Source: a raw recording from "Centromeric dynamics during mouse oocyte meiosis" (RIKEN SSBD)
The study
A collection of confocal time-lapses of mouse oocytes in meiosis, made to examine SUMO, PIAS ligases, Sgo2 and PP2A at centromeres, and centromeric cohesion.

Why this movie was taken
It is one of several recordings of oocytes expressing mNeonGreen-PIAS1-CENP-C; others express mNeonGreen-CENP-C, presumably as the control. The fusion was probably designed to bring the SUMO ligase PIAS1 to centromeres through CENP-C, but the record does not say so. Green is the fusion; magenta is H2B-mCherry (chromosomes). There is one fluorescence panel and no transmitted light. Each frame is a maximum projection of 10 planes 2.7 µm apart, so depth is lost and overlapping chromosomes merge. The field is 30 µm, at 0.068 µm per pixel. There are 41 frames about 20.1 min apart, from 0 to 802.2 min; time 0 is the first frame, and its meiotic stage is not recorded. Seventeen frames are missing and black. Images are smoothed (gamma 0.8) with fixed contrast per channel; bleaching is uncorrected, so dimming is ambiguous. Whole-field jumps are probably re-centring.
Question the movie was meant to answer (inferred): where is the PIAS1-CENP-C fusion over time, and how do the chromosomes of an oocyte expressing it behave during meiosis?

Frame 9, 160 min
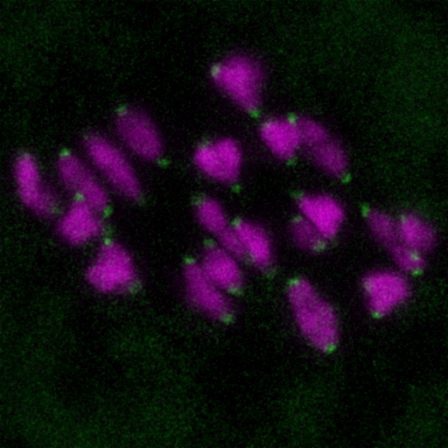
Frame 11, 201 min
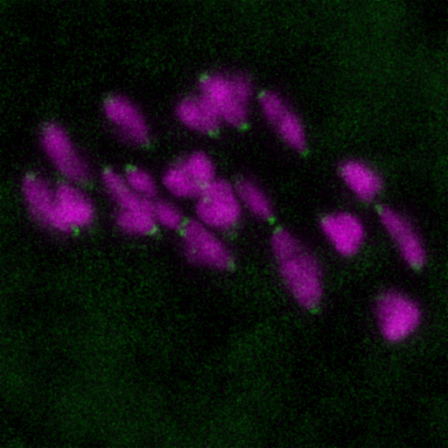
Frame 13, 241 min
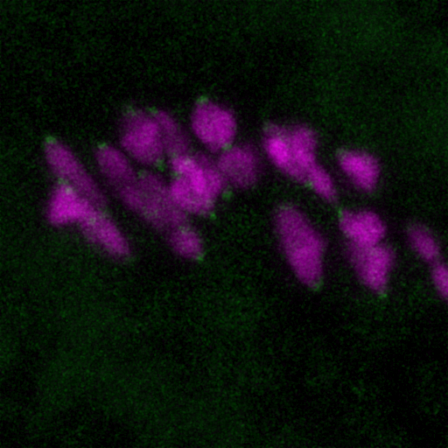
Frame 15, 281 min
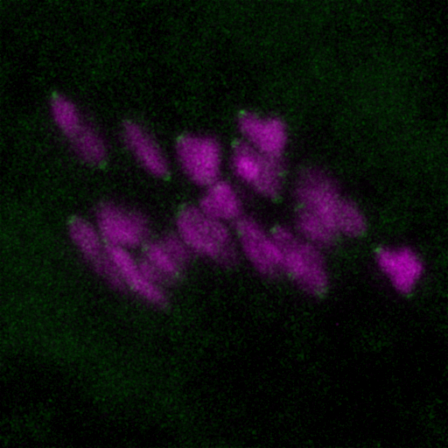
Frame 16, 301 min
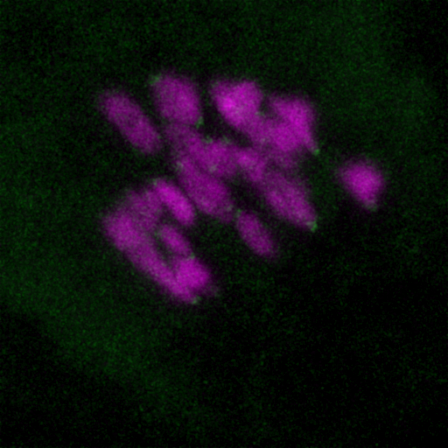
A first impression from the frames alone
Bivalents share a stretch axis for about two hours before they gather at an equator. Seen: from 160 to 281 min most bivalents lie along nearly one axis, and several have PIAS1-CENP-C foci at opposite ends. Their centres still spread about 20 µm along that axis. At 201-241 min the group is even drawn out obliquely, partly along the rods. From 301 to 361 min the group becomes a band across the same axis, while the rods hardly turn. So the arrangement of the population changed while the pulling axis stayed fixed. Established: mouse oocytes usually collect bivalents near the future equator and then stretch them. Inference: kinetochore pulling may have come early relative to arm-directed (chromokinesin-like) centring. Equator-directed forces may be weak, or the early spindle may be unusually long or disorganised. One oocyte without a matched control cannot assign this to the fusion.

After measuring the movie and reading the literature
Chromosome pairs line up before gathering
In this mouse egg cell the paired chromosomes all pointed the same way for at least two hours while still scattered along that direction and only then drew together, but one control egg cell without the PIAS1 part did so for as long, so the order of events cannot be blamed on the fusion protein.

What could not be tested comes first. This movie has no spindle marker, no depth and no recorded envelope breakdown, and the set has no ligase-dead fusion. Cause and timing relative to normal are therefore open.

In meiosis I each chromosome pair (bivalent) must be pulled towards opposite poles and placed at the spindle equator. The usual account for mouse oocytes is a prometaphase belt first, then stretching as the spindle elongates. The first reader saw alignment and stretching before gathering.

That pattern is real in this oocyte. In 5 of 5 available frames from 160 to 281 min, bivalents share one axis (Q 0.74-0.83, p<0.001) while centres span 19-24 um along it. From 301 min the span is 10-14 um and the axis has hardly turned. Foci sit at both ends in 36 of 53 elongated objects, consistent with bipolar pulling but no proof of attachment. The late band's right angle to the rods is visible but statistically weak.

The group was also not an even cloud: in projection it was an oblique band at 33-44 deg to the rods in all five frames, robust to threshold and mostly to removal of the farthest object. Simulated plates or rings perpendicular to the rods almost never project like this.

Could processing have made it? Axis, spread and shape are measured within single frames, so re-centring, bleaching and missing frames cannot create them. Missing frames blur onset and duration; edge clipping in two frames distorts shape and lowers spread; maximum projection merges bivalents and hides depth. Projection of a perpendicular plate is very unlikely, but a truly oblique plate remains possible.

The proposed meaning is not supported. The same order appears in 4 of 5 other oocytes, including 2 of 3 controls without PIAS1. One CENP-C control shows it in 8 of 9 frames over the same 121 min; the other repeats are short and weaken at p<0.01. One control does not show it reliably. Thus parallel-but-scattered bivalents do not mark the fusion. Against an ordinary reading, alignment here is tighter, the axis steadier, the oblique band unmatched in five oocytes, and gathering later than in three oocytes of another session. A same-session control is too loosely timed to settle this. Homologues separated between 361 and 441 min.

The nearest paper opened is PMC3816256: without Sgol2, bivalents stretch instead of forming a belt. Asynchronous stretching is described in PMC12457643. What is left as new is one lasting oblique band in 1 of 6 oocytes, noticed first and tested afterwards. The source paper was not found. Tubulin imaging with 3D tracking from envelope breakdown, in CENP-C and ligase-dead fusion oocytes, would decide.

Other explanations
1. Individual spindle geometry (sheared, long or late-bipolarising) in this oocyte, about 15%. For: oblique band in 5 of 5 frames; a single random look at 15 scattered bivalents gives ratio >=1.8 at 30-60 deg in 1.1-1.5%. Against: frames are not independent, the shape was noticed first and tested afterwards over six oocytes, and there is no spindle marker.
2. Fusion effect (early pulling or weak centring), about 7%. For: late gathering, tight alignment. Against: control L14 matches the duration; the other 2 fusion oocytes are shorter (45-60 min) and lack the oblique band.
3. Tilted plate or ring perpendicular to the rods, under 5%. In simulation, an oblique elongated projection with spread SD >=5 um and rods at >=80% length arises in 0 of 20,000 plates and about 0.01% of rings. A ring alone can reproduce the large spread with near-full rod length in 1.5% of views, so spread by itself is weaker evidence than shape. Simulation dimensions (10 um radius, 2 um thickness) are my assumptions. A physically oblique plate is not excluded.
4. Display artefact, under 2%: see the full report.

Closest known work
Nearest: PMC3816256 (passages opened). Sgol2-deficient mouse oocytes 'undergo visible stretching instead of forming a prometaphase belt', and the demarcation of congression and bi-orientation 'was largely absent'. Same: stretching before a belt, H2B-mCherry live imaging. Different: a knockout with delayed bi-orientation; here a control shares the order, and Sgo2 is not measured. It also gives the normal ball-belt-barrel order.
PMC12457643 (passages opened): normal belt then elongation; bivalents in the inner equator stretch earlier than outer ones (citing Takenouchi 2024, not opened). Same: asynchronous stretching. Different: no oblique band in the passages read.
PMC12214816 (passages opened): MPS1 inhibition and chromosome misalignment; different cause.
PMC7253481 (opened, only references matched): not informative.
Left as new: only the lasting oblique band, in one oocyte.

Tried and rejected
Rod length as a sign of early pulling: inconclusive (4.3 um in the window, 4.4 late; comparison windows 3.5-4.7), since fused bivalents bias segmentation. An object-only axis was noisy and replaced by the rotation test. Spindle outline from dark green background: too irregular to measure. Timing from NEBD: not measurable here. Gathering was not always final elsewhere: PIAS1 L4 and L7 spread again after 241 min (SD 4.4-4.9 um at 256-271; 4.5 at 271), partly from outliers, so a first-gathered time is approximate. My first draft called the group a 'sheet' and the L1 control a weak repeat; both are now narrowed. Movie limit of 5 reached; a last literature search was refused.

